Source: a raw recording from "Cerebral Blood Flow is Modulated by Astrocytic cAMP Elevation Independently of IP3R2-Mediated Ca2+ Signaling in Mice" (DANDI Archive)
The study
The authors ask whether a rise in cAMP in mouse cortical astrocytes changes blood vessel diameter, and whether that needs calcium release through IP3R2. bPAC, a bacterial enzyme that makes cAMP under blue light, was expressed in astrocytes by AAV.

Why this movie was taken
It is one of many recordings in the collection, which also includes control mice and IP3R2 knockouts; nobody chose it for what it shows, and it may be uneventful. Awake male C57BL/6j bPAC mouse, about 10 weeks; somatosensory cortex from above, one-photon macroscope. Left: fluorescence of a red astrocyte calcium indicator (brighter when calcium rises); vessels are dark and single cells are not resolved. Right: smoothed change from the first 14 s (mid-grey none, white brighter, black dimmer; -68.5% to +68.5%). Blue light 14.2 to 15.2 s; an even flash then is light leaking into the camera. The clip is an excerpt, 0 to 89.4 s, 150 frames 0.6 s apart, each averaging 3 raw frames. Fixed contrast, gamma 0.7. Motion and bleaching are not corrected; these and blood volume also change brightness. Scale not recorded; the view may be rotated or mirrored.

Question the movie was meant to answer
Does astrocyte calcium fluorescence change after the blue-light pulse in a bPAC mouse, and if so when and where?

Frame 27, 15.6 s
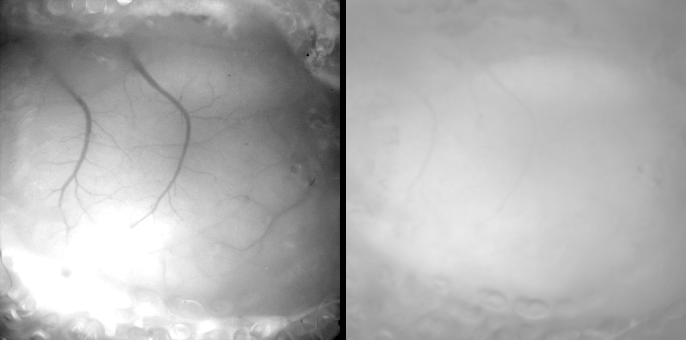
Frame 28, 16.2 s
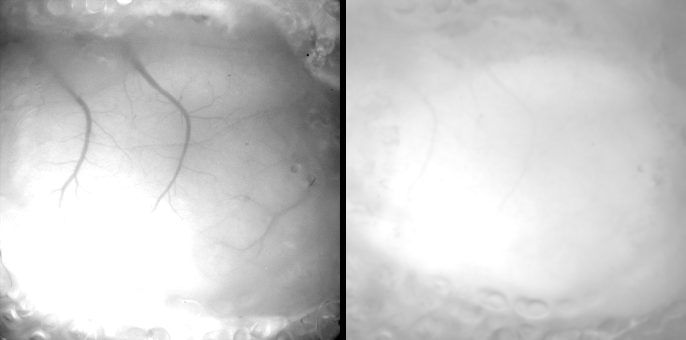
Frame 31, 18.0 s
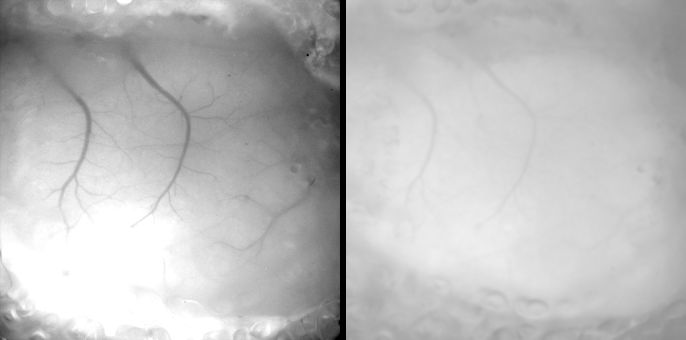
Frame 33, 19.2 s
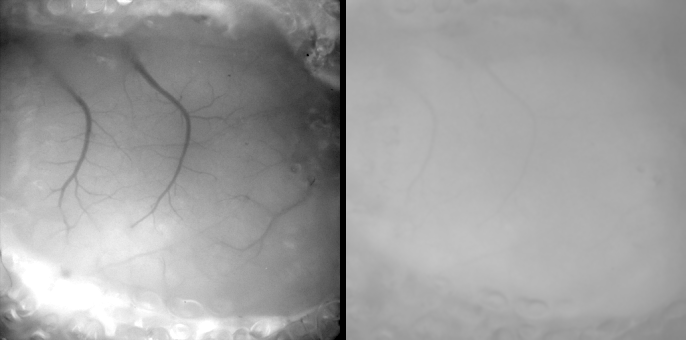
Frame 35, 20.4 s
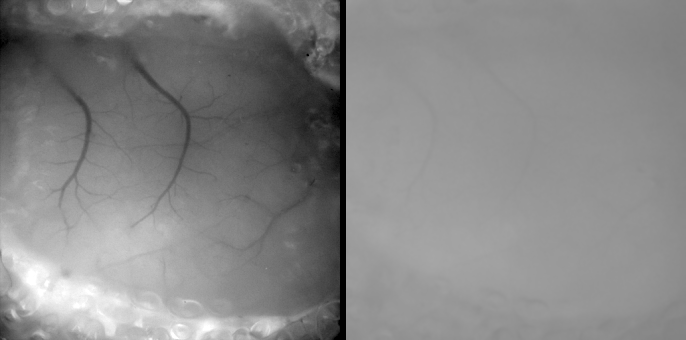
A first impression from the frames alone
A 1-s light pulse is followed by a large, brief, nearly synchronous astrocyte signal that ends while cAMP is probably still raised. Frames: the signal keeps growing after light-off (15.2 s), peaks near 16.8 s at 56% or more with part of the map at its ceiling, then roughly halves every 1.2 s to about 12% at 20.4 s and 7% at 22.2 s. Established: bPAC outlasts its light by seconds. Inference: calcium is not a simple readout of cAMP level. Release may respond to the rate of cAMP rise, or may end through IP3-receptor inactivation or store depletion. A brief light-evoked arousal response, or blood absorption cutting the decay short, remains possible.

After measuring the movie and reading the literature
Short astrocyte calcium burst after blue light
In all five recordings from three light-sensitive (bPAC) mice, a one-second blue flash was followed by a large astrocyte fluorescence signal that mostly faded within seconds, but in three of the five a weaker signal lingered for tens of seconds, and nothing here measured whether cAMP was still raised.

What is untested comes first: cAMP, behaviour and a calcium-insensitive reference were not recorded, no IP3R2 knockout was listed, and there was one control movie. So the cause of the signal, and any calcium-cAMP mismatch, is inference.

What is seen is real. After the pulse the cortex brightens almost at once, goes on brightening for about 1.5 s after the light is off, peaks at 16.8 s some 65 points above its pre-pulse level, and halves in about two seconds. Unsaturated blocks peak within one frame of each other and the image does not move. All five bPAC recordings, from three mice, show such a transient, each larger than any other rise in its own clip. Averaging three raw frames blurs its onset but could not create a decay over several seconds.

Two results narrow the reader's meaning. First, the signal does not fully end. In this movie it stays about 9% or more above baseline to about 42 s and fades by about 55-60 s; three of five bPAC recordings have this tail, two of five and the control do not. The two without it fit the reader's view better. The bone margin shows the tail in the same proportion, so its exact source in space is blurred by scatter. Second, rapid offset is not special. Spontaneous transients in the same movies, without light, mostly have half-decays of 1-2.5 s, much like the evoked ones.

The control is ambiguous. It rises 14 points with the same peak time, but 7.6% of other positions in that movie rise as much, so chance is possible. Its largest spontaneous event exceeds its response, whereas in five of five bPAC recordings the evoked peak is 3.3-6.2 times the largest other event. That favours a bPAC contribution; yet two bPAC peaks (21 and 25 points) are not far above the control's.

The best-supported account is a bPAC-dependent calcium rise combined with light-evoked arousal. The same group reported startle-like vascular responses to a blue LED in control mice (PMC10487464). Photoswitching of a red indicator explains growth after light-off poorly in the two largest responses, but that argument is weak in 123 and 130048.

That cAMP outlasts the peak is plausible: a bPAC-driven current in neurons halves in 10 s. The nearest published result is PMC6981284, where astrocyte calcium was brief and cAMP long under noradrenergic stimulation. What may be new is the brief response to directly made cAMP and the slow tail in three of five. The source paper was not openable and probably plots the mean response (inference).

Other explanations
1) The reader's: release that senses the rate of cAMP rise, or ends by IP3-receptor inactivation or store depletion (20% as sole account). For: 5 of 5 bPAC peaks exceed the control; a bPAC-driven cAMP-gated current in neurons halves in 10 s (PMC8522238), so cAMP may well outlast the peak. Against: similar decays occur with no light; calcium stays up in 3 of 5; cAMP unmeasured. In the other 2 of 5 calcium does return near baseline by 22-38 s, which favours the reader.
2) Arousal alone (20%). For: possible control response with the same timing; falling size in three recordings of one mouse (76, 65, 25; order inferred from file numbers). Against: control response may be chance; its spontaneous events were larger than its response, unlike 5 of 5 bPAC recordings; 3 of 5 bPAC peaks are 3-5 times the control; tail absent in the control.
3) Calcium-independent photoswitching of an mApple-type indicator (5%). For: indicator not named; photoswitching is documented (PMC4846379); leak scales partly with baseline. Against: growth for about 1.5 s after light-off in 121 and 120; RdLight1 photoswitching fades within 1 s (PMC11095934). In 123 and 130048 there is little or no growth beyond the flash level, so there this argument is weak.
4) Blood absorption shortening the decay (15% as a contributor). For: light dilates vessels in naive mice (PMC5290324). Against: fitted widths of three trunks change by about 5% or less, but this cannot see capillary volume.
5) Motion: excluded.

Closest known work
Nearest: PMC6981284 (opened). Noradrenergic fibre stimulation: astrocyte calcium peaked at 11 s and returned by 70 s despite continued stimulation, while cAMP peaked at 33 s and lasted 118 s; air puffs raised calcium with little cAMP. Same: brief calcium, long cAMP. Differs: receptor-driven, both messengers measured. Left as new: a brief calcium rise after direct light-made cAMP, and a slow tail in 3 of 5 recordings. PMC10487464 (opened): similar macroscope, controls responded to the LED; vessels, not calcium, in awake mice. PMC8522238 (opened): bPAC kinetics in neurons. PMC4846379, PMC11095934 (opened): photoswitching. PMC5290324 (opened): light dilates vessels; astrocyte calcium not raised, which counts against a direct light effect on astrocytes. PMC13355343 (abstract only): beta receptors raised cAMP without calcium in olfactory-bulb astrocytes. PMC8578705 (abstract only): IP3 receptors close after an initial response.

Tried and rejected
Motion (at most 0.1 px). Display ceiling as the source of the shape: unclipped median and unsaturated blocks give the same shape. Processing: averaging 3 raw frames (0.6 s) blurs onset and mixes leak into frames 25-26, and can hide a spread faster than about 0.6 s, so 'synchronous' means within a frame; it cannot create a decay over 4-6 s. The baseline is the first 14 s with no bleaching correction; bleaching would lower late values, not create a tail, but spontaneous activity in those 14 s shifts zero by a few points (pre-pulse range -1.9 to +7.3 in the main movie). The excerpt ends at 89.4 s and covers one pulse, so refractoriness is untested. Contrast is set per movie; values were rescaled to percent before comparison. 130048's right panel was clipped during the flash (89%), so only its later frames are used. Large-vessel change: none clear. Not runnable: IP3R2 knockout, cAMP imaging, reference fluorophore, more controls.

